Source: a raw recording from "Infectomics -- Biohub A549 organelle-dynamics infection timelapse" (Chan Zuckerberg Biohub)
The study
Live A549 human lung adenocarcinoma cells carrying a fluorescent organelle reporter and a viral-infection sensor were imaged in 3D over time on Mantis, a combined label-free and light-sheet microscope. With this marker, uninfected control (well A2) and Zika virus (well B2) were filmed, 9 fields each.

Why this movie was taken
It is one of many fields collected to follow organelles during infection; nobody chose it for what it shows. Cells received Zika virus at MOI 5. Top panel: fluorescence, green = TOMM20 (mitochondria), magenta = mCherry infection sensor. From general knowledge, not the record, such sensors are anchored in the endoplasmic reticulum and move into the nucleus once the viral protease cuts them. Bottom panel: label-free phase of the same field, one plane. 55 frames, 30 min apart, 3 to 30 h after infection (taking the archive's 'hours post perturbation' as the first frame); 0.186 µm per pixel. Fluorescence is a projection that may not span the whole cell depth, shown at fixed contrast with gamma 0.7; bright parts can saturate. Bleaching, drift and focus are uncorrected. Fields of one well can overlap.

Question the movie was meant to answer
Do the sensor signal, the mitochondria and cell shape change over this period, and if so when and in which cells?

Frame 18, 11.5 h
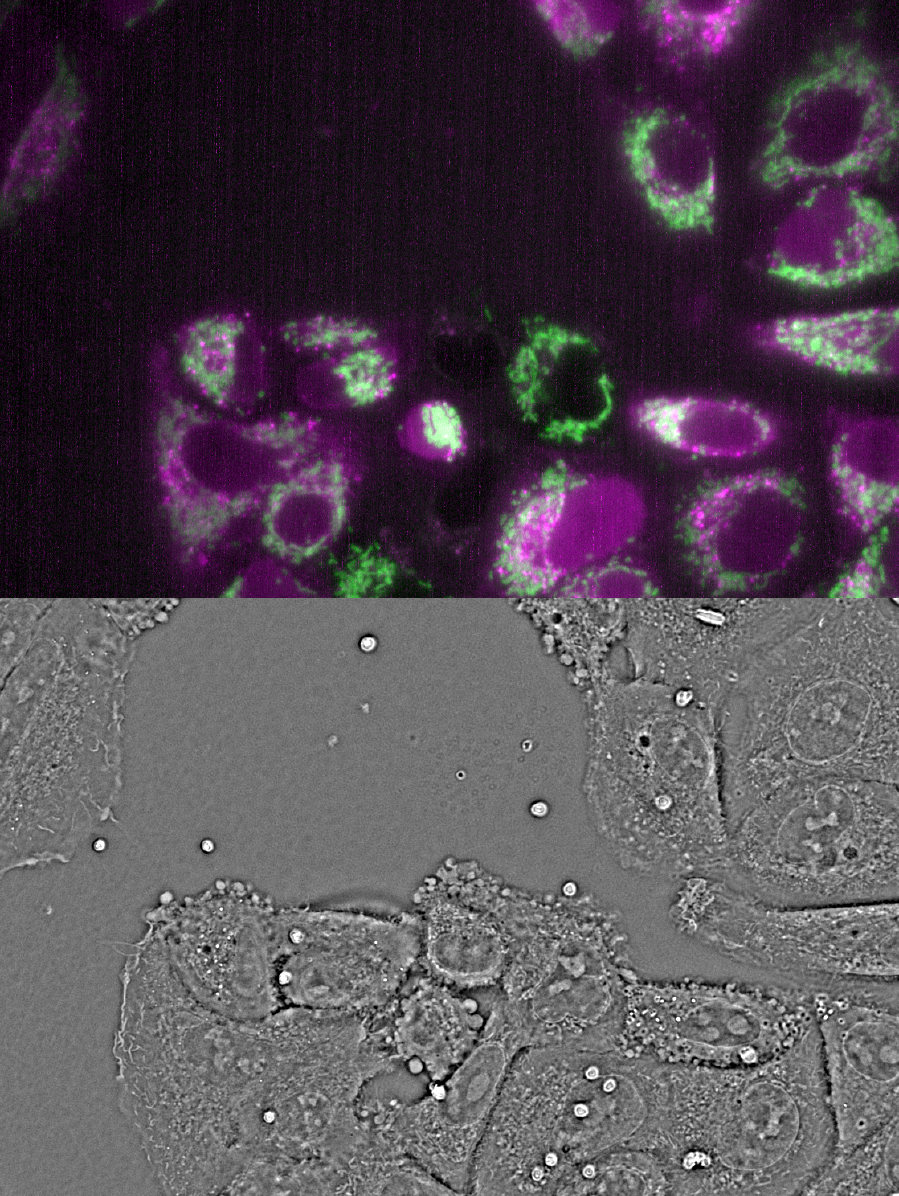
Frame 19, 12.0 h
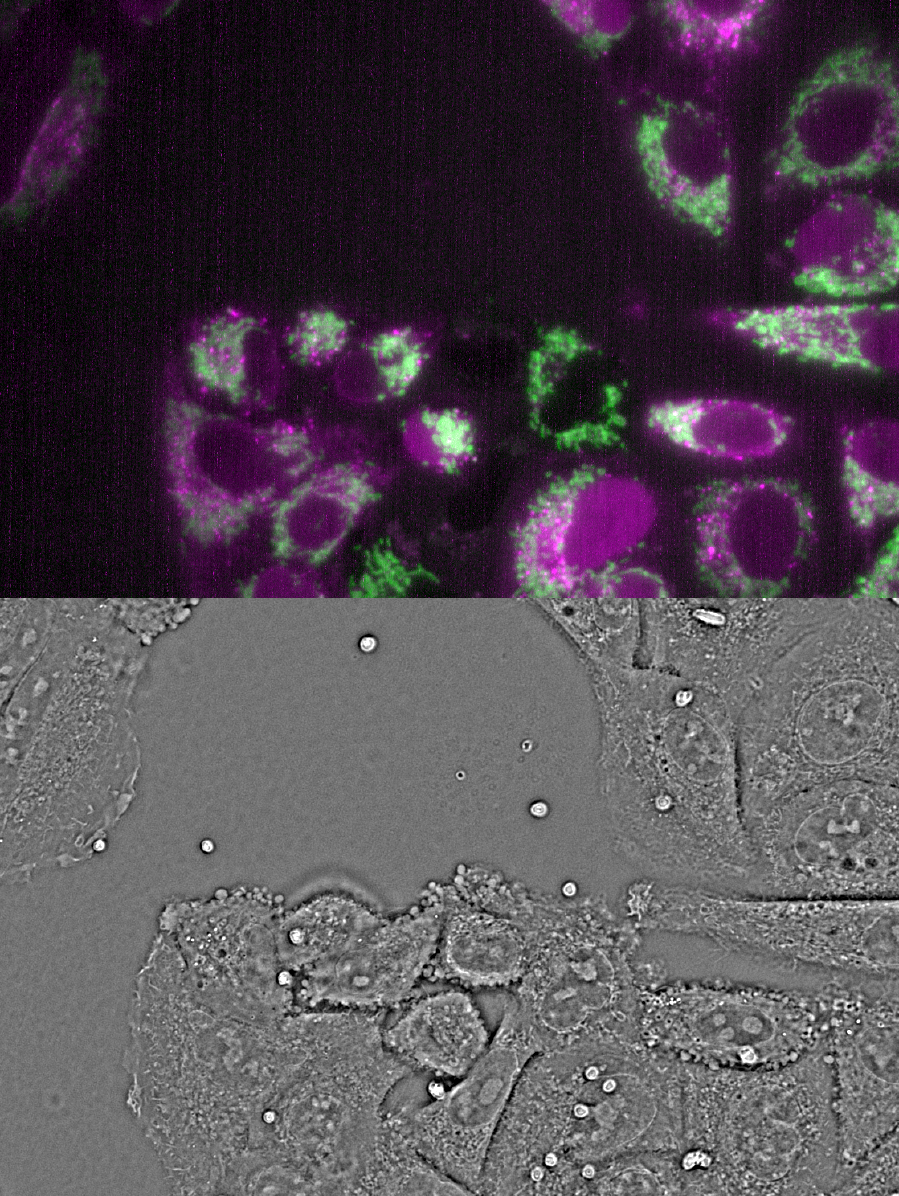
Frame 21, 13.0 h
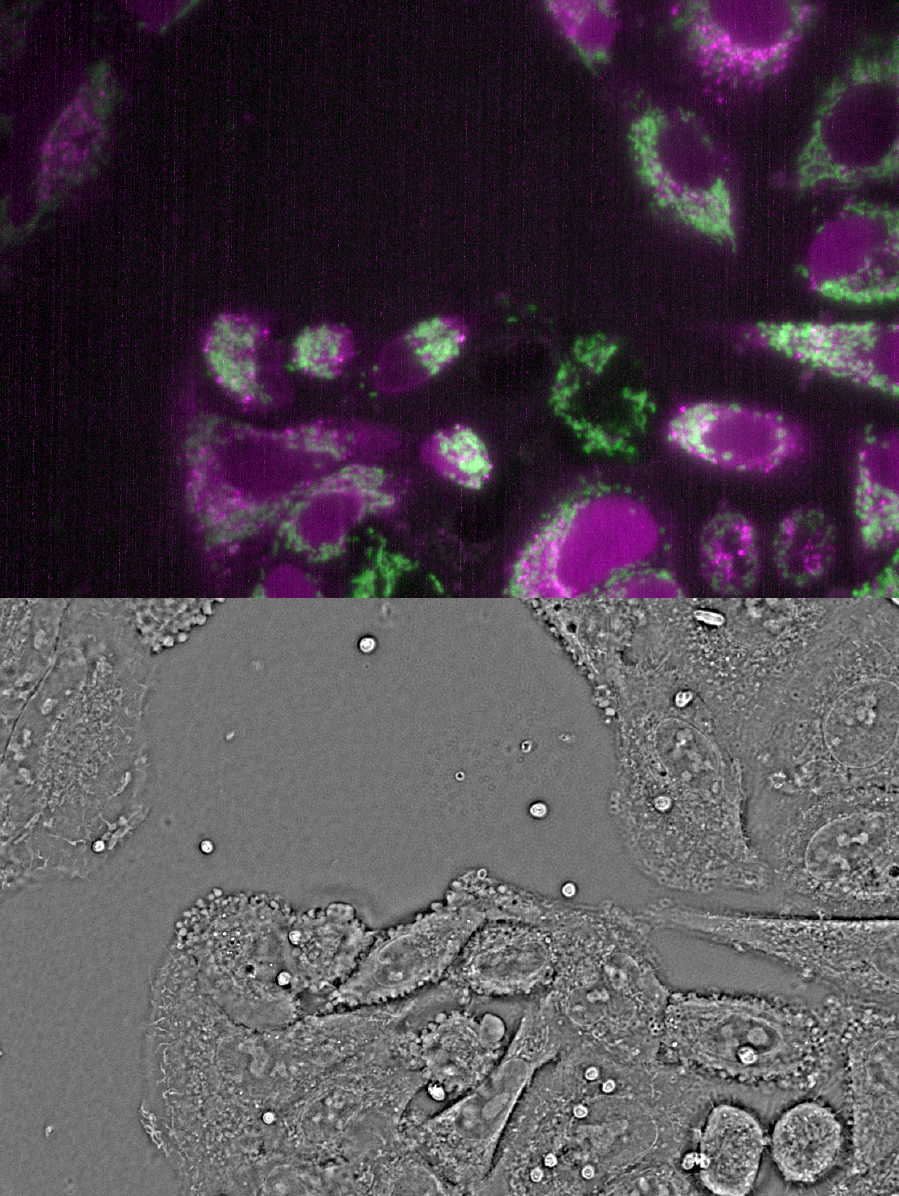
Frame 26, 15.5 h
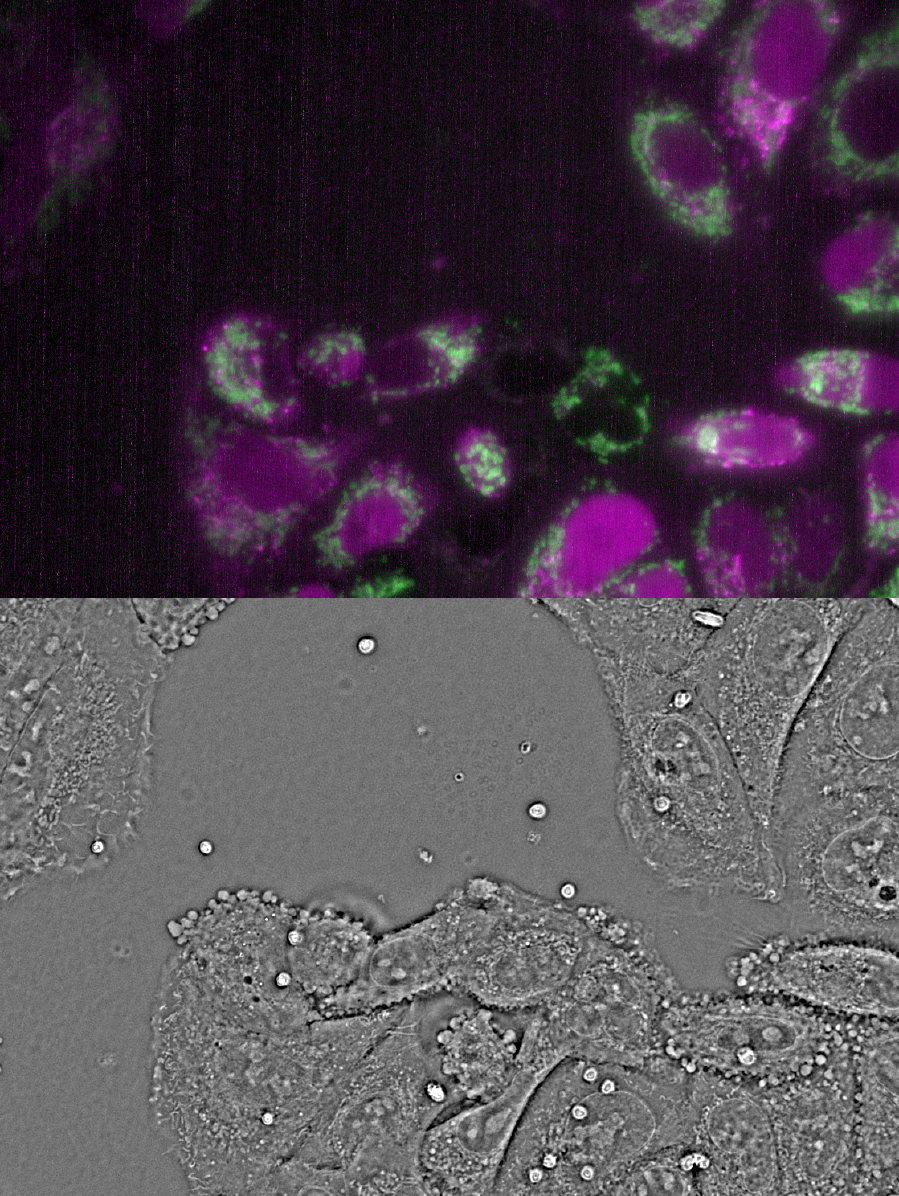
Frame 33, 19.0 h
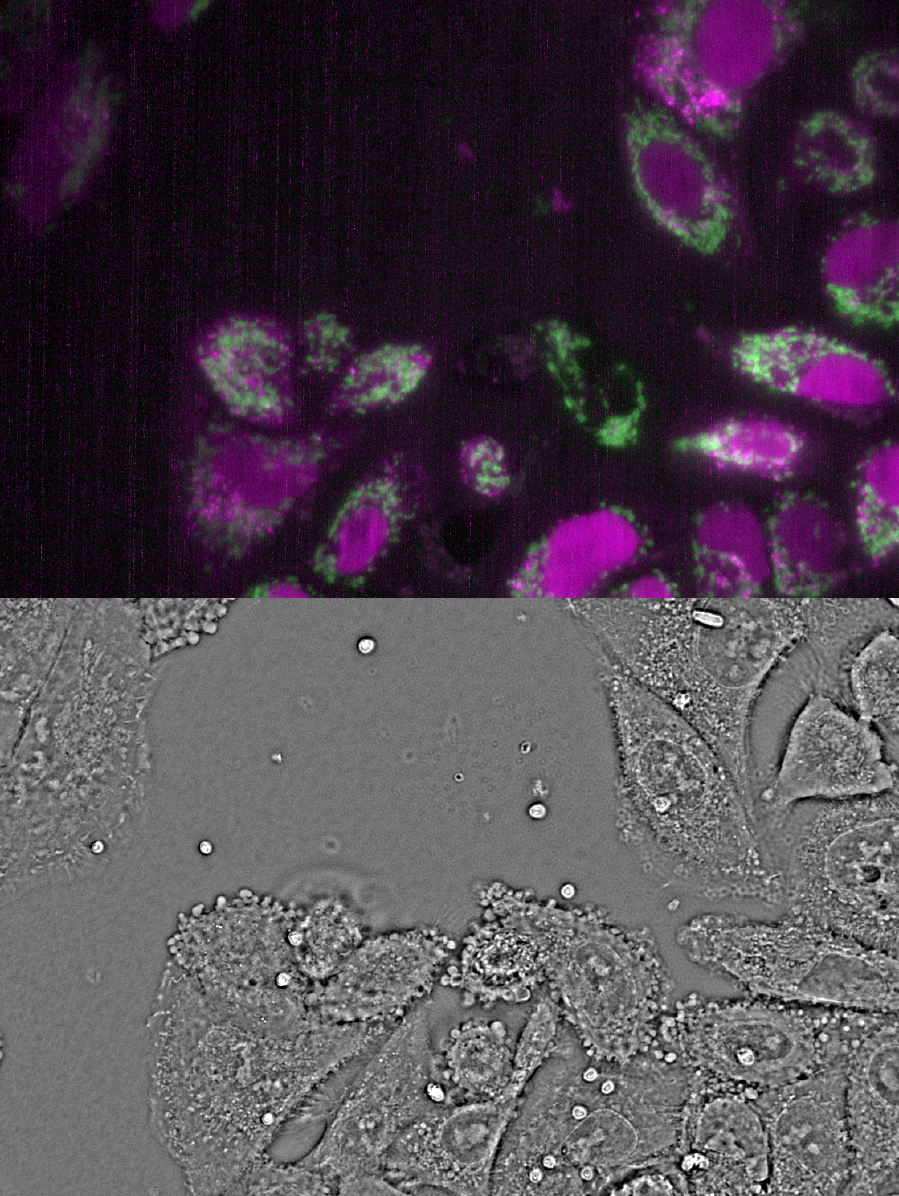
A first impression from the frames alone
Unequal inheritance of sensor-rich puncta comes before faster nuclear filling in one daughter. Seen: at 13.0 h one newborn daughter carries more bright sensor puncta, and at 13.5 h these form a strong patch beside its nucleus while its sister has almost none. By 15.5 h that daughter's nucleus is ahead, and it stays brighter for hours. Inference: mitosis may partition sensor-bearing ER, lysosomes, or membranes carrying viral replication sites unevenly, giving sisters different infection kinetics. More uncut sensor alone would also give a brighter nucleus, and one pair cannot decide.

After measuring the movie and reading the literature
One sister cell gets more sensor, fills sooner
When one Zika-exposed cell divided, the daughter with about twice the infection sensor had a nucleus that brightened hours before its sister's, but uninfected cells can also split the sensor unevenly, so this one pair does not show that the two sisters were infected differently.

The key test, protease activity per sensor in each sister, cannot be run on these movies; no viral marker or uncleavable sensor is present. What follows rests on one pair.

The event is real. A cell beside the long-standing diffuse cell was in metaphase at 12.5 h and gave two daughters by 13.0 h. The left daughter had 2.4 times the bright sensor puncta of its sister then and 8 times at 13.5 h, when they formed a patch beside its nucleus. Its whole-cell sensor was 1.6 to 2.0 times higher; mitochondrial label differed by 1.3 to 1.4 times. The projection may not span the cells, so part of the excess could come from depth, but not easily all of it. The sister was not empty at 13.0 h.

The nuclei began nearly level. The left was 1.6 times brighter by 14.5 h, peaked at 1.9 times at 18 h and was 1.22 times brighter at 28 h. Its nucleus filled 2.4 times faster up to 19 h and 0.83 times as fast afterwards.

Unequal partition is supported; different infection kinetics is untested. Nuclear signal relative to each cell's own sensor is equal in the sisters from 17 h (0.96 to 1.04), the result the first reader named as refuting. Two cautions apply. The nucleus comes to dominate the total, which pulls the ratio to one. And in the first hour the left cell's ratio climbed from 0.54 to 0.91 while its sister's stayed flat, so an earlier start of cleavage is possible.

Other pairs are mixed. Puncta were unequal by at least 1.5 times in 5 of 5 infected pairs and 1 of 2 uninfected pairs at the first measured frame, so the split does not need virus. Of 3 infected pairs followed, the puncta-rich sister's nucleus stayed ahead in 2 and fell behind in 1. Sensor amount alone is not a full account: in pair D the sisters' nuclear/whole-cell ratios differ (0.67 to 0.80), and in pair B they differ at 13.5 to 15.5 h. These pairs were chosen by visibility, and no rule can be drawn.

What the puncta are is unknown. mCherry resists acid and often collects in lysosomes (established knowledge), so lysosomes or Golgi-related membranes are as plausible as ER or replication sites (inference).

Random unequal vesicle inheritance is known in T cells (PMC7867409) and protease-cleaved nuclear reporters are known for flaviviruses (PMC9640912). I found no sister-cell study with such a reporter, and the record has none. The result is a caution: sisters should not be ranked by nuclear brightness without knowing how much sensor each inherited.

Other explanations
1. Sisters differ in viral protease or replication membranes from birth (about 15%). For: L's nucleus rises within an hour of birth while R's is flat; pair D's nuclear/total ratios differ; pair B's differ for a time. Against: equal ratios later in the hit; asymmetry without virus (M); B reverses. No viral marker.
2. Projection or focus favours one sister (about 15% as a main cause, likely a contributor). For: TOMM20 also favours L, 1.1-1.4x at f21-24, and fluctuates to 1.7 at f26. Against: sensor ratio exceeds TOMM20 ratio in each of f21-24; nuclei stay unequal for 15 h.
3. Unequal synthesis or degradation of sensor after birth (about 10%). For: whole-cell mean ratio drifts from about 2.0 to 1.2. Against: already 1.6x at the first two-cell frame.
4. Saturation, gamma, repeated frames, green bleed-through: not enough to produce it.

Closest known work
Nearest: PMC7867409 (opened, passages): lysosome-related granules of dividing human CD8+ T cells split unevenly and at random (23% of telophases outside 40-60% for CD107a), and granule level affects killing. Same: unequal vesicle inheritance with a later difference. Differs: no virus, other cargo.
PMC9640912 (opened, passages): ER-anchored, protease-cleaved NLS reporter in DENV-infected U2OS; nuclear signal starts about 8 h and rises linearly, normalised to an ER marker. Same sensor principle; no sister-cell analysis in the passages read.
PMC3511357 (opened, passages): partition at division accounts for 17% of NANOG noise. Same principle, model-based.
PMC8836802 (opened, passages): asymmetric lysosome inheritance in human neural stem cells; fate-linked, no virus.
PMC12706016 (search result only): unequal mitochondria in neural progenitors.
Left as new: one sister pair seen with a flavivirus sensor. No such study found (titles and abstracts only).

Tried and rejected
- Puncta load as a predictor: 2 of 3 followed infected pairs agree (hit, D), 1 reverses (B: nuclear ratio 1.00 at 11.5 h, 1.30 at 13.5 h, 0.64 at 26.5 h). In D the leading sister also had 1.6x the TOMM20. Too few to judge.
- Sensor amount as the sole cause of nuclear lead: fits the hit from 17 h and B from about 17.5 h (0.95-1.07, but 1.21 at 21.5 h); fails in D and in B at 13.5-15.5 h. In B some nuclear discs lie at the outline edge, so single values are soft.
- Asymmetry needing infection: rejected by uninfected pair M (1 clear case).
- Control nuclei in M and K: ratios jump 1.60 to 2.18 and 1.03 to 0.54 between frames through overlapping cytoplasm, so no control for nuclear lead exists here.
- TOMM20-zone cytoplasm as denominator: for the hit, nuclear/cytoplasm is 0.43 v 0.72 at 13.5 h, 0.86 v 1.08 at 17 h, 1.12 v 1.00 at 19 h, 1.49 v 1.69 at 28 h; L is never clearly ahead.
- Pairs A, C, E, F, H, I, J, L, N, O, P, R, S: overlapping, out of field, dim, a repeat view or no division confirmed; not measured.

